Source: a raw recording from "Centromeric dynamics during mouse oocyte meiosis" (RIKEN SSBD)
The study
The collection holds confocal time-lapses of mouse oocytes in meiosis, made to follow SUMO, PIAS ligases, Sgo2 and PP2A at centromeres, and centromeric cohesion.

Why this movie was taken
It is one of several recordings of oocytes expressing tagged SUMO1, SUMO2 or SUMO3; here SUMO3 in its conjugatable (gg) form, going by the folder name. "NG" in the file name probably means a NeonGreen tag. No drug or other treatment is recorded. Left panel: fluorescence, a maximum projection of 10 planes 2.7 µm apart; green is tagged SUMO3, magenta is not named but is probably H2B-mCherry (chromosomes). Right panel: transmitted light, middle plane only, so the panels need not show the same depth. Field 30 µm, less than a whole oocyte; 0.085 µm per pixel. 63 frames about 10 min apart, 0 to 621.1 min; 35 are missing and black. The stage at the first frame is not recorded. Whole-field jumps are probably microscope re-centring. Images are smoothed, gamma 0.8, with fixed contrast per channel, so a weak channel can show mostly background; bleaching is uncorrected. Projection can overlay objects at different depths.

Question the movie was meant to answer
Where is tagged SUMO3 relative to the chromosomes, and does its distribution change during the recording?

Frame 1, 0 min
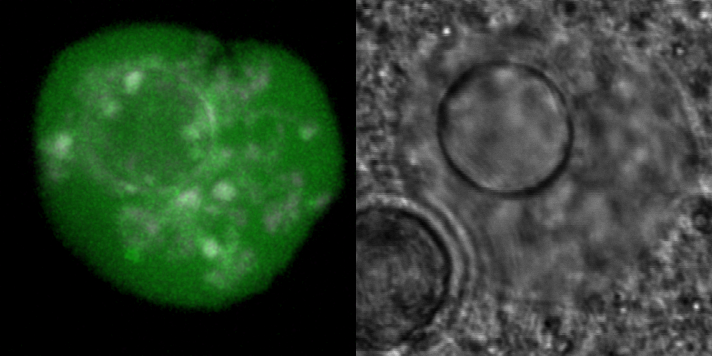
A mouse oocyte carries its duplicated, recombined chromosomes in a large nucleus, the germinal vesicle, until meiosis resumes. The envelope then breaks down, the chromosomes condense, a spindle forms, and homologues separate in anaphase I while centromeric cohesion holds sister chromatids together. SUMO3 ending in the gg motif can be attached to proteins through E1, Ubc9 and ligases such as PIAS, and removed by SENP proteases. The movie asks where it sits relative to chromatin, including centromeric regions, and whether that changes; signal alone cannot separate free from conjugated SUMO3.

The oocyte is still at the germinal vesicle stage. Tagged SUMO3 fills a nucleus about 26 µm across and drops sharply at its border, so the envelope is intact and retains it, with little signal in the cytoplasm. Transmitted light shows the smooth, roughly 11 µm nucleolus, where SUMO3 is dimmer. The probable H2B signal forms loose, uncondensed patches and a partial rim around the nucleolus. SUMO3 is enriched on the brightest chromatin clumps, probably pericentromeric heterochromatin (chromocentres), although no centromere marker confirms this. One small SUMO3 spot lacks obvious chromatin and may be a nuclear body. The dark sphere beside the nucleus is probably an oil droplet left by microinjection.

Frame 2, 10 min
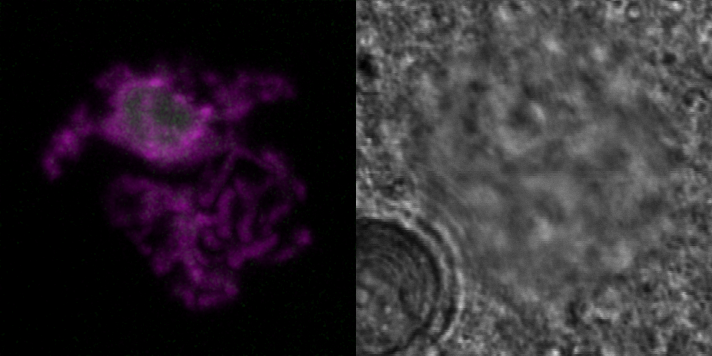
The oocyte has resumed meiosis: its germinal vesicle has broken down and the chromosomes are condensing. Nuclear SUMO3 has almost vanished, the border is no longer clear and the nucleolus has lost its sharp outline, so the envelope has become permeable, probably driven by CDK1–cyclin B. Escape into the far larger cytoplasm probably dilutes a mostly mobile SUMO3 pool, but the surrounding cytoplasm does not visibly brighten, so dilution below the display floor cannot be told from SUMO3 loss. All this by the next frame is fast, and an unrecorded gap is possible.

The chromatin patches have become rods and curved threads, probably bivalents, still scattered across the former nuclear area, with no sign of spindle assembly. Others crowd around a roughly 5–6 µm core where the nucleolus was. The clearest remaining SUMO3 is a haze in this core, perhaps bound to nucleolar remnants, with weaker traces on the threads around and below it. The bright chromocentre-like SUMO3 foci are gone, and no distinct centromeric spots are visible.

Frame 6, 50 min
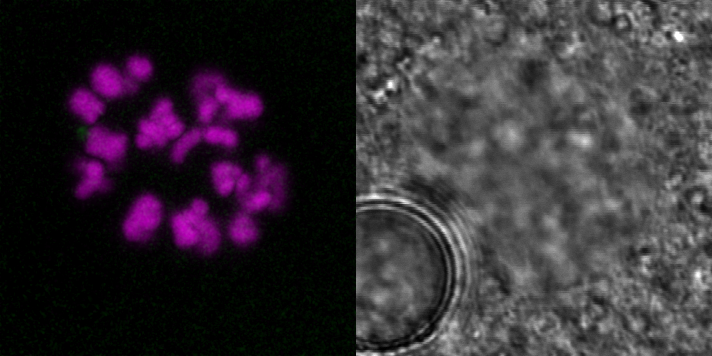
The oocyte has condensed its chromosomes into compact bivalents and is probably entering prometaphase I. The threads seen at 10 min are already thick, short bodies by 40 min; over the next 10 min they compact and separate further, and an open loop, probably homologues joined by chiasmata, partly closes up. Condensin, activated under CDK1, probably drives this. About a dozen bodies or clusters can be distinguished, fewer than the 20 mouse bivalents, so some must touch or overlap in projection.

The chromatin-wrapped nucleolar core has dispersed, and most bivalents now lie around a chromosome-poor centre, within about 18 µm. In other mouse oocytes, early spindle microtubules push chromosomes outward into such a ring, but no spindle is visible here.

SUMO3 has lost its nucleolar haze but still weakly coats the condensing bivalents. At 40 min its signal follows their outlines, about four to five times that between them; by 50 min the difference has fallen to about twofold. Release or deSUMOylation of chromatin proteins as chromosomes compact would fit. The signal is patchy and cannot be assigned to centromeres. One brighter focus, present by 40 min at the edge of the chromosomes, lies just outside them at 50 min; it could be a nuclear-body remnant or an aggregate.

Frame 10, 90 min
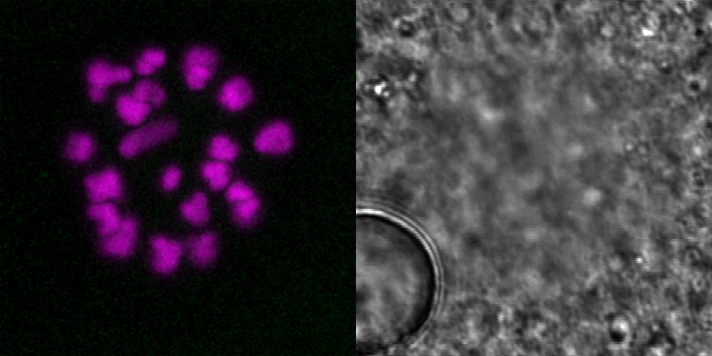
The oocyte is individualising its bivalents in early prometaphase I. At 60 min several still form fused-looking clusters; by 90 min these have mostly resolved into about 17–19 compact bodies, close to the expected 20, and the set has spread from roughly 18 × 17 µm to 19–20 µm across. In other mouse oocytes, growing microtubules and chromosome-arm motors spread bivalents over a microtubule ball, which would fit, although further compaction and changed overlap in projection could also separate them. Several bodies now lie across the formerly emptier centre, so this looks more like a shell or loose ball than a flat ring. There is no metaphase plate or visible spindle, and one rod about 5–6 µm long is probably a bivalent seen side-on.

The extrachromosomal SUMO3 focus is brighter at 60 min but gone at 90 min; it may have dissolved or left the imaged volume. SUMO3 is also leaving the bivalents: only a trace remains on them at 60 min, and by 90 min the signal on them equals the weak diffuse signal between them. Chromosomal SUMO3 is thus lost over the first hour and a half of prometaphase, without detectable centromeric retention.

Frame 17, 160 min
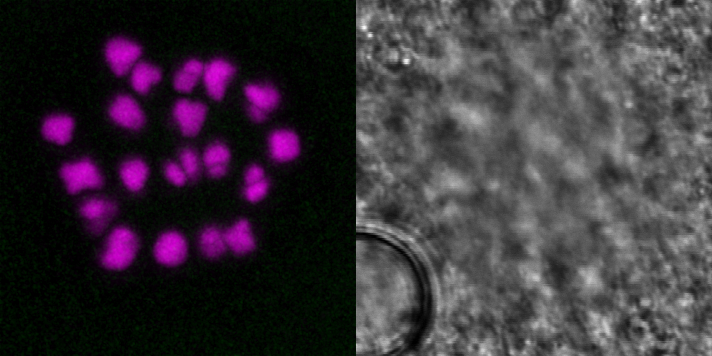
The oocyte has now fully individualised its bivalents and is still in early prometaphase I, about 2.5 h after envelope breakdown. About 20 compact bodies can be distinguished, matching the expected 20 bivalents, although the closest pair near the centre could be one bivalent with two lobes. Several show two- or four-lobed outlines, as expected for homologues still joined by chiasmata. The 5–6 µm rod is no longer recognisable, so that bivalent has probably shortened or turned end-on.

The set has spread modestly, from 19–20 µm to about 22 × 20 µm, with bivalents still across its middle and no metaphase plate. Continued outward pushing by a growing microtubule ball would fit, but the intervening hour is unrecorded and no spindle is discernible. In other mouse oocytes, stable kinetochore attachments take hours to form, so this lack of alignment is not in itself a sign of arrest.

SUMO3 remains undetectable on chromosomes or at centromeres at this contrast.

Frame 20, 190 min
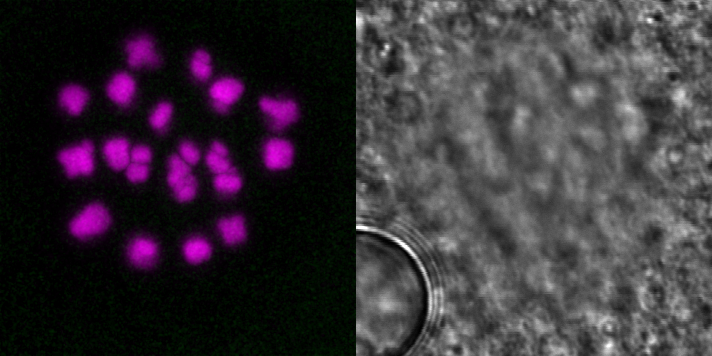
The oocyte is shuffling its bivalents within the shell rather than spreading it further, so it remains in prometaphase I. The set stays about 20–21 µm across, while bivalents inside and at the rim change neighbours and turn. Near the centre, several scattered bodies give way by 190 min to close groups in a loose band. This could be early congression, but bivalents still lie well outside the band, and overlap in projection could also produce it. Lateral microtubule contacts and short-lived kinetochore attachments probably drive the movement, as in other mouse oocytes. Several bivalents stay clearly two-lobed, with no sign of homologues separating.

The close central pair at 160 min looks like one two-lobed bivalent at 170 min, so the earlier count is better read as about 19 visible, with one probably hidden by overlap.

SUMO3 still shows no chromosomal or centromeric enrichment at this contrast, so bivalent movement begins without detectable accumulation there.

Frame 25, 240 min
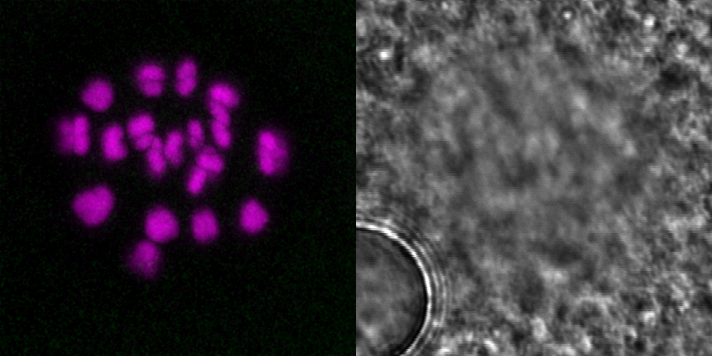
The oocyte is now turning many of its bivalents to face a common direction, probably as the microtubule ball becomes a bipolar spindle. At 190 min their long axes pointed in varied directions. By 240 min roughly ten are elongated and nearly parallel, and several show two lobes stacked along that axis. The lobes are probably homologues pulled toward opposite poles while chiasmata hold them together, although centromeres and microtubules are not visible to confirm this. The change falls within an unrecorded 50 min, so its pace is unknown.

Orientation is ahead of congression: the set is still about 20 × 19 µm, only slightly shorter along the shared axis, and there is no metaphase plate. The band suggested at 190 min has not tightened. A separate group on one side keeps rounder outlines, and its bivalents may be unoriented or tilted in depth. About 20 bodies are distinguishable, with no sign of homologue separation.

SUMO3 remains undetectable on chromosomes or at centromeres at this contrast, even as the bivalents align their axes.

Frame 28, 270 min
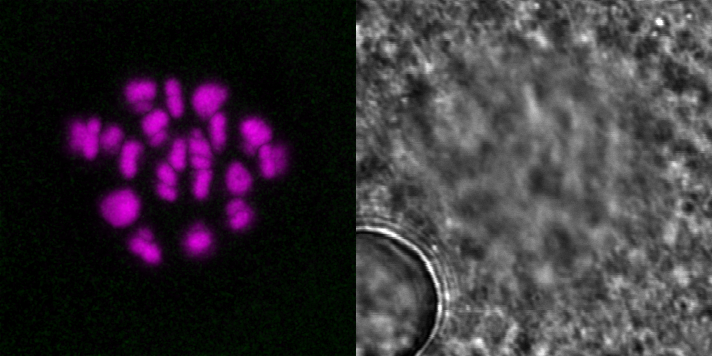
The oocyte is starting to gather its bivalents toward a future spindle equator, while still in prometaphase I. The set shortens along the shared bivalent axis, from about 18.5 to 17.5 µm by 260 min and then to under 16 µm at 270 min, while its width changes only from about 19.5 to 18.5 µm. Compression mainly along this axis fits congression on a bipolar spindle, with kinetochore microtubules and chromosome-arm motors probably moving outlying bivalents inward, although tilting of the whole set could contribute. There is still no metaphase plate.

More bivalents are also orienting. In the formerly rounded group, two now show paired lobes, one oblique to the shared axis, while the largest remains round and may be seen end-on. Transmitted light shows faint streaks roughly parallel to the bivalent axes, possibly spindle fibres. About 19–20 bodies remain distinguishable, with no homologue separation.

SUMO3 still shows no detectable chromosomal or centromeric enrichment at this contrast.

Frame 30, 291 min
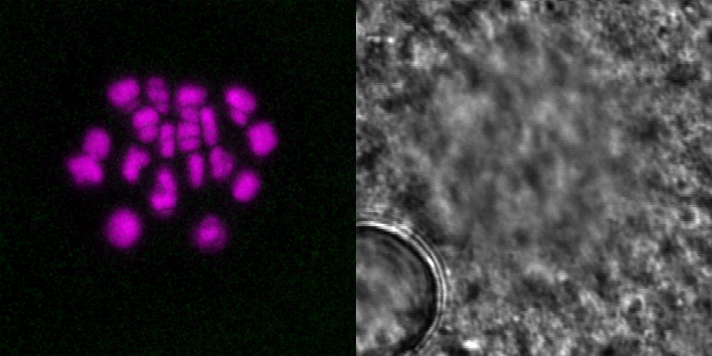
The oocyte is continuing congression slowly, with most bivalents drawn together while a few lag on one side of the set, so it remains in prometaphase I. The whole set shortens only modestly along the shared bivalent axis, from just under 16 to about 14.5–15 µm. Three bivalents lay outside the main group at 270 and 280 min. By 291 min only two do, and a larger, irregular body now lies at the group's near edge. This is probably the third bivalent overlapping an inner one, which fits inward transport by kinetochore microtubules or motors. The two laggards look round, so they may be end-on or not yet stably bioriented.

Central bivalents keep their common orientation and paired lobes, so homologues remain joined. About 18 bodies are distinguishable, probably because overlap has increased. The faint streaks at 270 min do not persist, weakening their reading as spindle fibres, though a granule-poor zone surrounds the chromosomes.

SUMO3 still shows no chromosomal or centromeric enrichment at this contrast.

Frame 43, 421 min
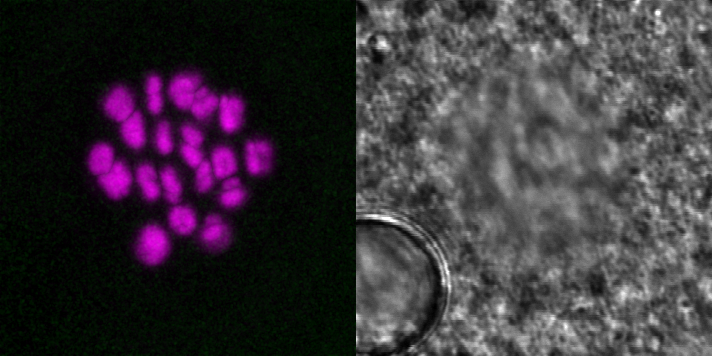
The oocyte has not carried congression through to a metaphase plate, almost 7 h after envelope breakdown. The set narrows from about 18 to 16 µm across, mostly by 311 min, but lengthens along the former shared bivalent axis from about 14.5–15 to 16.5 µm. It ends nearly round, with better separated bivalents. Unstable kinetochore attachments could have let bivalents slip back. Alternatively, the spindle may have tilted toward the optical axis, showing an equatorial group obliquely. A granule-poor zone only slightly larger than the set, without obvious poles beyond it, allows either reading; frames are missing between 311 and 351 min and between 351 and 421 min, so the path is only partly known.

The third laggard is separate again by 311 min and remains near the other two, so the inward movement inferred at 291 min was not sustained. About 19–20 bodies are distinguishable; central ones stay elongated and paired-lobed, and homologues have not separated. Other mouse oocytes usually have a plate by now, so this suggests delay unless tilt hides one.

SUMO3 shows no distinct chromosomal foci, but its average signal on the bivalents is now slightly, roughly 10–20%, above that between them at 351 and 421 min. This is close to the detection limit, yet was absent from 90 to 291 min, so SUMO3 may be starting to return to chromosomes. The diffuse signal around the bivalents also rises between 351 and 421 min.

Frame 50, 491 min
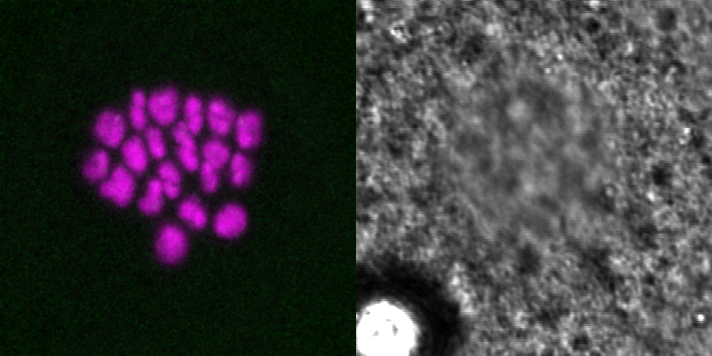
The oocyte is still in prometaphase I in this view, about 8 h after envelope breakdown, and SUMO3 is returning to its bivalents. The average signal on them exceeds that between them by about a sixth at 461 min, a quarter at 471 min and a third at 491 min, when small SUMO3 foci lie on many bivalents. The foci show no consistent preference for bivalent ends, and no centromere marker is present, so they cannot be called centromeric. The chromatin marker was almost as bright at 240–291 min with no SUMO3 excess, so leakage between channels does not explain them. Diffuse SUMO3 signal rises at the same time, by more than twofold since 421 min; a larger pool of tagged SUMO3 or renewed conjugation on chromosomes could each contribute.

The set shortens along the shared bivalent axis from about 16.5 to 15 µm, mostly between 461 and 471 min, while its width stays around 15–16 µm. Renewed inward kinetochore pulling would fit, but so would a small tilt of the spindle.

The third laggard, round at 421 min, shows two lobes by 461 min and remains two-lobed, lying obliquely at the group's edge. It may be biorienting or simply turning. Of the other two, one stays round, while the other shows a lobed outline at 461–471 min and looks round again at 491 min, so its shape probably reflects turning. Most other bivalents keep their paired lobes and common orientation; about 19–20 bodies remain distinguishable, with no homologue separation. Unattached kinetochores may be sustaining the spindle checkpoint, but neither is visible.

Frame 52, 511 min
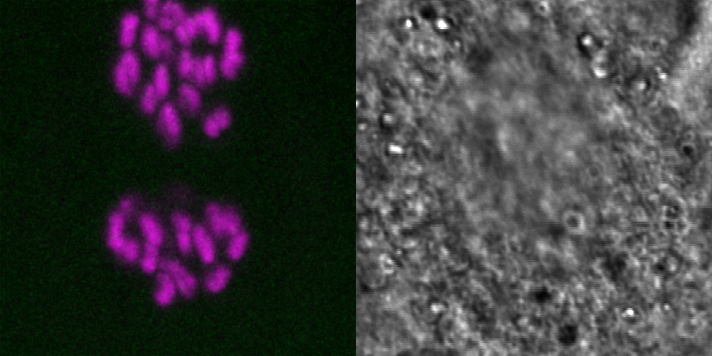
The oocyte has entered anaphase I: its homologues have separated into two chromosome groups. At 501 min it still had one set about 15 µm long, with many bivalents stretched along the shared axis and the laggard farther from the oil droplet again two-lobed. Ten minutes later a gap of about 4–5 µm divides two groups lying along that axis, with one cut off by the field edge. The checkpoint has probably been satisfied, letting APC/C activate separase, which cleaves Rec8 cohesin on the arms. Several separated chromosomes look split or curved, as expected if sister arms open while Sgo2–PP2A protects centromeric cohesion, although centromeres are not marked.

Each group remains deep along the axis. A tilted spindle now better explains the missing plate than failed congression, although a disordered plate remains possible. A faint chromatin haze beside one group could be a lagging or out-of-focus chromosome.

SUMO3 is on the bivalents at the brink of anaphase: at 501 min many carry faint foci, and their average signal is about a third above that between them. At 511 min the group cut off by the field edge still shows foci, about a fifth above its surroundings, while the other group shows almost none. Focal depth could contribute to this difference. SUMO3 is not enriched in the gap, where the midzone should form.

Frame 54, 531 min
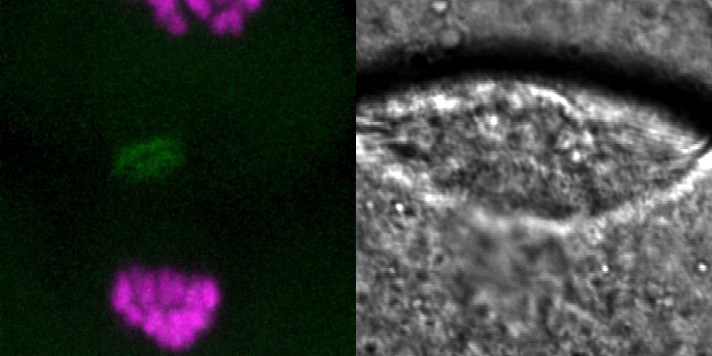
The oocyte is in late anaphase I to telophase I, probably with cytokinesis under way, and tagged SUMO3 has become concentrated both between the homologue sets and on the oocyte-side chromosomes. Within 20 min the gap widens from about 4–5 to nearly 20 µm, and the fully visible set packs from roughly 12 × 9.5 to 9.5 × 7 µm. Spindle elongation and pulling toward the poles probably act together, although tighter packing also widens the gap. Curved surfaces now cross between the sets in transmitted light, probably the forming polar body and oocyte overlapping.

SUMO3 forms a patch about 6 × 4 µm near the gap's midpoint, with two bands flanking a dimmer seam and no chromatin. This fits the spindle midzone or early midbody, though microtubules are unmarked. SUMO3 or its conjugates may bind midzone proteins; Aurora B, which interacts with SUMO2/3 in mouse oocytes, is one candidate, although antibody staining there placed SUMO2/3 on anaphase chromosomes and not in the midzone (PMC11496499).

The fully visible set, almost without SUMO3 at 511 min, now carries patchy signal about 1.7 times its surroundings. Relative to chromatin, this is roughly twofold stronger toward the pole than at the gap-facing edge. Centromeres lead poleward in anaphase, so centromere-near loading is possible, but no centromere marker tests it. The partly visible other set shows little. No chromatin remains in the visible gap, so the haze at 511 min did not persist as a laggard.

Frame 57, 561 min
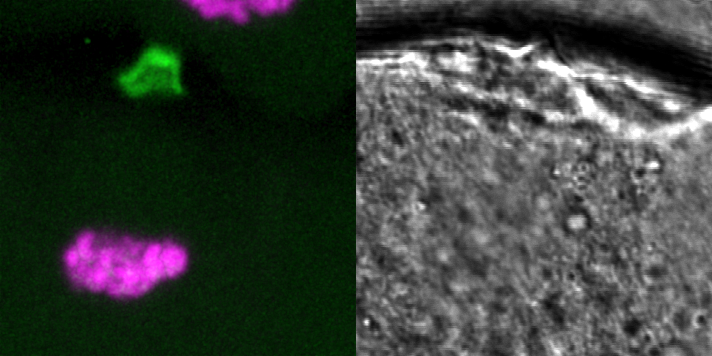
The oocyte is finishing cytokinesis of meiosis I, and tagged SUMO3 is now much stronger both at the probable midbody and on the oocyte's chromosomes. Over 30 partly unrecorded minutes, the two-banded patch becomes a compact, folded body about 5.5–6 × 4.5–5 µm, brightest along its polar-body-facing edge. SUMO3-poor clefts flank it, separating two regions of fainter cytoplasmic signal, so it probably occupies the narrowing bridge between oocyte and polar body. Packing of midzone microtubules and their proteins by the furrow could concentrate SUMO3, as could continued recruitment or conjugation.

The sets are no longer moving apart: the gap is about 17–18 µm, down slightly from nearly 20, though tilt could contribute. The oocyte's set flattens from 9.5 × 7 to about 10.5 × 6 µm, with no sign of a nucleus re-forming.

SUMO3 on this set has strengthened into many bright foci within the chromatin, averaging about 1.8 times the surrounding cytoplasm even though that cytoplasm has also brightened. It remains weaker, relative to chromatin, at the gap-facing edge than toward the pole. The visible part of the polar-body set shows only about a 15% excess, so SUMO3 is apparently loaded or kept mainly on the oocyte's chromosomes, unless depth or the field edge hides the rest. Renewed conjugation as CDK1 activity falls is one possible cause. Without a centromere marker, the foci cannot be called centromeric.

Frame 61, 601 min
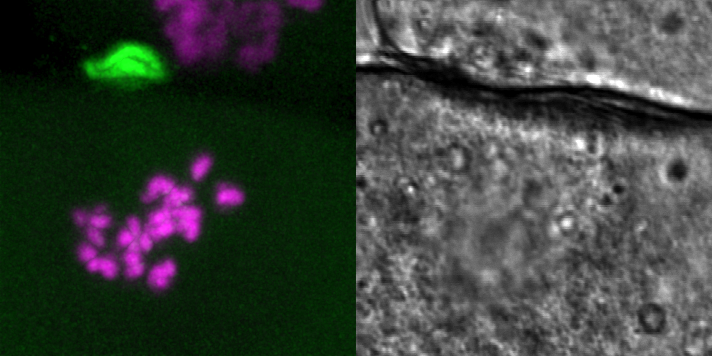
The oocyte has extruded its first polar body and is probably in prometaphase of meiosis II, without an intervening nucleus. Over 40 unrecorded minutes, its packed 10.5 × 6 µm set opens into a loose group about 14–15 × 11–12 µm, with roughly 14–17 bodies distinguishable. Several are V-shaped or two-lobed, as expected for sister chromatids held at their centromeres by protected cohesin. CDK1 reactivation and a newly forming spindle probably drive the spreading; a smoother, granule-poor zone surrounds them, but no spindle or plate is visible. The polar-body set is dimmer and more diffuse, through decondensation or defocus. It now lies beside the midbody, so the polar body has probably shifted or turned.

Tagged SUMO3 is brighter still at the probable midbody, now a curved plate about 7 × 3.5–4 µm with a thin dim seam, pressed along the oocyte–polar body boundary. This suggests retention or continued recruitment after furrowing.

SUMO3 persists on the oocyte's chromosomes but is falling: the average there is about 1.3 times the surrounding cytoplasm, down from about 1.8. The remaining signal forms patches and foci, strongest in the central cluster and on parts of several chromosomes rather than their whole length. Persistence near paired centromeres would fit, but overlap in the cluster and the lack of a centromere marker leave this open.

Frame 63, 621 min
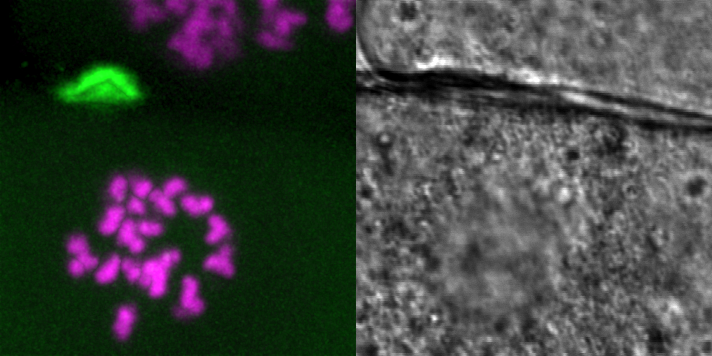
The oocyte is spreading and individualising its chromosomes in prometaphase of meiosis II. Over 20 partly unrecorded minutes, the crowded central cluster resolves into separate bodies around a chromosome-poor patch; about 18–19 are distinguishable, near the 20 dyads expected. Many are two-lobed or V-shaped, so sister chromatids probably remain joined at protected centromeres. The set is now about 14 µm across both ways, one outlier included. Outward pushing by a newly forming spindle would fit, as would tilting; a granule-poor zone persists, but no spindle or plate is discernible.

The polar-body chromatin shows distinct clumps, which weakens the decondensation reading at 601 min and favours defocus.

Tagged SUMO3 stays in the probable midbody, still about 7.5 × 3.5–4 µm with its dim seam, but the oocyte-facing layer has dimmed relative to the polar-body-facing one. Local loss, deSUMOylation or tilt could explain this.

SUMO3 is fading from the dyads while their chromatin signal stays strong: the average excess over nearby cytoplasm falls from about 30% to under 20%, leaving a few faint foci. Some sit at one end or edge of a dyad, where a centromere could lie, but this is not established. Part of the lost contrast comes from brighter cytoplasm. Loss as chromosomes re-enter prometaphase resembles the earlier loss after envelope breakdown.

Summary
The oocyte stores its chromosomes in a germinal vesicle, then separates homologues while keeping sister chromatids together. At 0 min, tagged SUMO3 filled the intact nucleus, with extra signal on chromatin clumps. By 10 min the envelope had become permeable, nuclear SUMO3 was mostly gone, probably largely by dilution, and chromosomes were condensing. SUMO3 still coated the bivalents at 40 min, faded by 60 min and was undetectable on them by 90 min. By 160 min about 20 bivalents were individualised and spread out. Many turned to a common axis by 240 min, and the set compacted until 291 min. It had lengthened again by 421 min, and no metaphase plate was ever visible, probably partly because the spindle was tilted. SUMO3 returned weakly to bivalents, perhaps from 351 min and clearly by 471–501 min. Homologues separated between 501 and 511 min, presumably through separase cleavage of arm cohesin. By 531 min SUMO3 lay between the sets and on the oocyte's chromosomes, and both signals were stronger at 561 min. By 601 min the polar body was extruded and the oocyte had probably entered meiosis II without rebuilding a nucleus; by 621 min its two-lobed chromosomes, probably sister pairs, were spreading, with little SUMO3 left on them.

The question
Largely answered for chromosomes, not for centromeres. SUMO3 distribution changes in a cycle: nuclear and on probable chromocentres at 0 min; on condensing bivalents at 40–50 min; not detectably on chromosomes from 90 to 291 min; in faint chromosomal foci at 471–501 min; strongest on the oocyte's set at 531–561 min, at about 1.7–1.8 times the surrounding signal; then falling to about 1.3 at 601 min and 1.2 at 621 min. From 531 min it is also at the probable midbody. The frames at 0, 40, 270, 491, 531, 561 and 621 min show this best, but most of the chromosomal signal needs raised contrast in the SUMO3 channel alone. Other oocytes expressing tagged SUMO3 or SUMO2 in this collection also show early chromosomal loss and late return, and one SUMO2 oocyte shows the same post-anaphase peak, fading and midbody. Fixed-stage staining likewise finds SUMO2/3 on mouse oocyte chromosomes in meiosis I (PMC11496499). Centromeric localisation is unresolved because no centromere is marked. Signal alone cannot distinguish conjugated from free SUMO3, and missing frames hide some transitions.

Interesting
1. Chromosomal SUMO3 peaks after homologues separate, mainly on the oocyte's set and toward its pole, then fades in meiosis II. It may modify proteins that carry centromeric cohesion through the meiosis I–II transition. The peak is clear; the poleward bias is only suggestive of centromeres, and depth may exaggerate the difference from the polar-body set. Co-image a centromere marker and Sgo2, and test PIAS depletion or a SUMO E1 inhibitor added at anaphase I.

2. The probable midbody has two SUMO3 layers around a dim seam, and by 621 min the oocyte-facing layer is dimmer. SUMO3 may mark proteins flanking the midbody core, with unequal retention on its two sides. The layers are clear; their meaning is uncertain, and the brightest parts are clipped. Co-image tubulin, Aurora B and MKLP1, and compare gg with a conjugation-deficient SUMO3.

3. Diffuse cytoplasmic SUMO3 begins rising between 351 and 421 min, before anaphase, and is several-fold higher by 621 min. Continued translation from injected mRNA, or release from conjugates, could explain it, and a larger pool may help chromosomes regain SUMO3. The rise is clear and recurs in other oocytes; its cause is not known. Measure whole-oocyte intensity with a co-expressed free fluorophore, with and without cycloheximide.

